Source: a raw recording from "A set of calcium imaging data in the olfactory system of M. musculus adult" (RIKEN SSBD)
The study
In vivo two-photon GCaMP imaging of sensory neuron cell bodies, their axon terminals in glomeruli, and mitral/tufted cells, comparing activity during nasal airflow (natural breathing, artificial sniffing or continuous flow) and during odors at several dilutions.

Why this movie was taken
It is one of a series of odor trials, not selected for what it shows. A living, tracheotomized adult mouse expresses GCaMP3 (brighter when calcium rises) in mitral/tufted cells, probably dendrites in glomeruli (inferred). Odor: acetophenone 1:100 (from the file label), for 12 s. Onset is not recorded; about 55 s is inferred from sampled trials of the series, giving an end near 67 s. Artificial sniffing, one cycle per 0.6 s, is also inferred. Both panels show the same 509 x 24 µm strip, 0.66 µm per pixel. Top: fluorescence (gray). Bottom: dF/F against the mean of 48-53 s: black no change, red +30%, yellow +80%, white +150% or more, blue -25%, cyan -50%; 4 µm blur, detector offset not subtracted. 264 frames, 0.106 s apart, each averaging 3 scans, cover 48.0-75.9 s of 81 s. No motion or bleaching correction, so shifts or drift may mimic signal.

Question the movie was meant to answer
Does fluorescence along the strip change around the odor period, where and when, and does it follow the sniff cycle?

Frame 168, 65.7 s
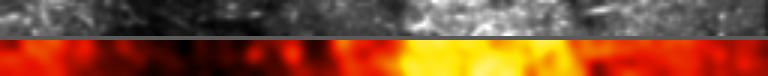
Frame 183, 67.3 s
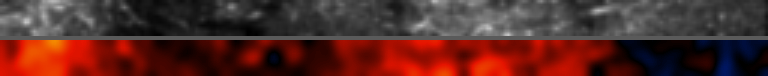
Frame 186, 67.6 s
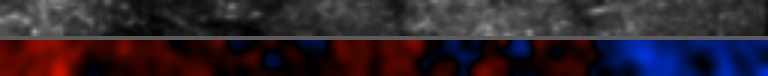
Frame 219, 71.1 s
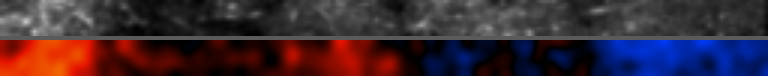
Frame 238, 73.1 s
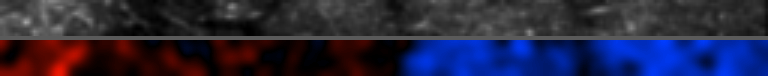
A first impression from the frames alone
Two regions with matched late odor responses leave the odor in opposite states. Late in the odor these two regions respond almost alike: by the notes, near-end peaks reach about +39% and far-end peaks about +33 to +43%, with low troughs in both. When the odor ends, the near end keeps pulsing to +40-48%, nearly twice its pre-odor swing. The far end drops to -15 to -20% and its pulses shrink from about 12 points to 2-4. The main stretch had the strongest odor response but returns only to slightly below baseline. The after-effect therefore does not scale with the size of the odor response, so a general rule such as 'more activity, more adaptation' fails. Known biology offers receptor-specific adaptation, slow odor clearance from some receptors, presynaptic GABA-B inhibition of sensory terminals, and lateral inhibition. My inference is that each glomerulus carries its own signed after-effect, so airflow sampled after the odor is reported through a temporarily altered map. A uniform focus or bleaching artifact cannot easily enlarge one beat while abolishing another. The notes report the same divergence in three other acetophenone trials.

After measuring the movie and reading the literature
Neighboring smell glomeruli leave an odor in opposite states
In one field of one mouse, in all four odor trials examined, two nearby patches of the smell-processing brain area that were both active late in a 12-second odor did the opposite when it ended: one stayed bright and pulsed harder with each artificial sniff, while the other fell below its starting level and nearly stopped pulsing for about four seconds.

What could not be tested comes first: no clean-air trial, flow trace, odor-clearance record, drug or sensory-axon movie was available, so cause is inferred throughout, and everything comes from one field, apparently one mouse.

A glomerulus gathers the axons of sensory neurons bearing one receptor, so each can keep its own history with an odor. In 4 of 4 acetophenone trials, two patches part when the odor ends. The near patch stays up and pulses with each artificial sniff 1.6-1.9 times as strongly as before. The far region sinks below baseline and its pulses shrink to 0.27-0.35 of their former size. In this movie, late in the odor, both had been near +30% (far edge +20%).

It is not an imaging fault. Structures move less than a pixel and keep their texture, saturation is negligible, and the far region loses far more pulse than brightness. Frame averaging and the choice of baseline do not create it.

Several measurements narrow the original wording. The late match holds within 3 points for the inner far region in 3 of 4 trials, and for the outer far region in none. The near patch began much higher and adapted more. The far silence is brief, with pulses at 70-80% by 72-76 s. The middle strip also comes out raised. The main stretch ends below baseline in 3 of 4 trials.

The timing within a sniff adds something. In 4 of 4 trials near pulses come 66-69 degrees earlier during odor, about 110 ms, and remain 46-57 degrees early afterward, at late-odor size. That suggests continued odor drive more than ordinary air meeting a sensitized map. My best explanation is residual or slowly released acetophenone at the near patch, with far glomeruli suppressed below their airflow-driven baseline by adaptation or inhibition. Two results count against it. In 4 of 4 trials the near and middle patches dip for about 1.2 s at offset and then rise. And main and far also keep some phase advance without being raised. A rebound within the bulb, or an unrecorded flow change, stays open.

That after-effects fail to scale with response is not established: only four or five patches were seen, and within each half of the strip the two rise together (rho 0.69-0.92).

The nearest paper I opened, PMC13066794, already reports lasting post-odor states in mouse glomeruli. What remains is the opposite sniff gain and the lasting timing shift, neither found in passages read. The source paper could not be read and may show both. This is a reproducible case of a known kind.

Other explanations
1. OFF rebound or persistent activity made in the bulb or by feedback, without residual odor (30%). For: dip then rebound in 4 of 4; PMC13066794 reports persistent OFF states in mouse glomeruli. Against: near's pulses continue the odor's size and most of its phase; near is up during and after, not inverted. Not testable here.
2. Airflow or valve change at odor off (15%). For: phase stays advanced in near, main and far in 4 of 4; no flow trace; no clean-air movie. Against: one shared change must raise near's pulses 1.6-1.9x and cut far's to about 0.3x at once, so it needs glomeruli of different flow tuning. Not excluded.
3. Focus tilt or motion (3%). For: left half positive, right half negative. Against: sub-pixel shift, texture kept, far loses about 70% of pulse but 23-38% of level, sign flips sharply at an image border.
4. Bleaching, offset subtraction, frame averaging or baseline choice (under 2%). Against: opposite signs, recovery, offset-free ratios, odd/even and baseline checks.
5. Lateral inhibition from the strongly driven main stretch onto far (20%, a version of the main explanation). For: far adjoins main. Against: far stays most suppressed after main has fallen. Inhibitory cells were not imaged.

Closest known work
NEAREST, opened (passages): PMC13066794. Mouse mitral/tufted glomerular imaging; ON and OFF responses anticorrelated, persisting seconds after odor; inhibition release, adaptation and feedback suggested. Same: signed, glomerulus-level post-odor states. Different: GCaMP6f, 5-s odors; passages read did not treat sniff gain or phase; here near is up both during and after. Left as new: opposite sniff-pulse gain in neighboring patches plus a lasting phase advance, in one field.

PMC8059884 (passages): glutamate onto mitral/tufted dendrites; some glomeruli return slowly after offset, and pre- and postsynaptic signals match. Same: slow decay in some glomeruli. Different: 2-s presentations in that passage (other analyses 4 s); no opposite pulse gain in passages read.

PMC4585128 (passages): 30-s odor depresses later responses for minutes; title attributes this to reduced peripheral input. Same: post-odor depression. Different: tested with repeat odor pulses, not baseline airflow.

PMC13116878 (passages): basal glomerular activity is glomerulus-specific and partly airflow-driven; a baseline that could be suppressed.

PMC7378796 (passages): sniff-locking; cites phase advance with faster artificial airflow. No post-odor change in passages read.

PMC4672005 (passages): mitral/tufted temporal profiles change with concentration and adaptation.

PMC3761593 (Patterson 2013, 'odor afterimage'): not in the open collection; title seen only in reference lists.

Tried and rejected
- Focus or motion: rejected as main cause.
- Saturation, clipping, repeated frames: negligible.
- Display scaling: colored and gray panels agree in sign, differ in percent scale.
- Averaging of 3 scans per frame: frames are 0.106 s against a 0.6 s cycle and average equally before and after odor; odd and even frames give the same gain direction in 4 of 4. The file covers 48-76 of 81 s, so full recovery is not seen.
- Baseline window: three choices keep near positive and far negative in 4 of 4; main in trial 10 is -1 to +5, so its sign there is uncertain.
- General scaling rule: over 38 column bins, late vs post rho is -0.04, 0.14, -0.03, 0.01; within each half it is 0.69-0.92. Bins are not independent; with about four or five patches the strip cannot reject or support a rule.
- Inverted afterimage across the strip: no negative correlation (same rhos).
- Sniff-clock drift: frequency medians 1.665-1.667 Hz in 4 of 4; main phase flat from 63 to 76 s.
- Phase in dark bins x 160-280 is noisy and unused; far phase right at 68 s (pp 2-3) is unreliable.

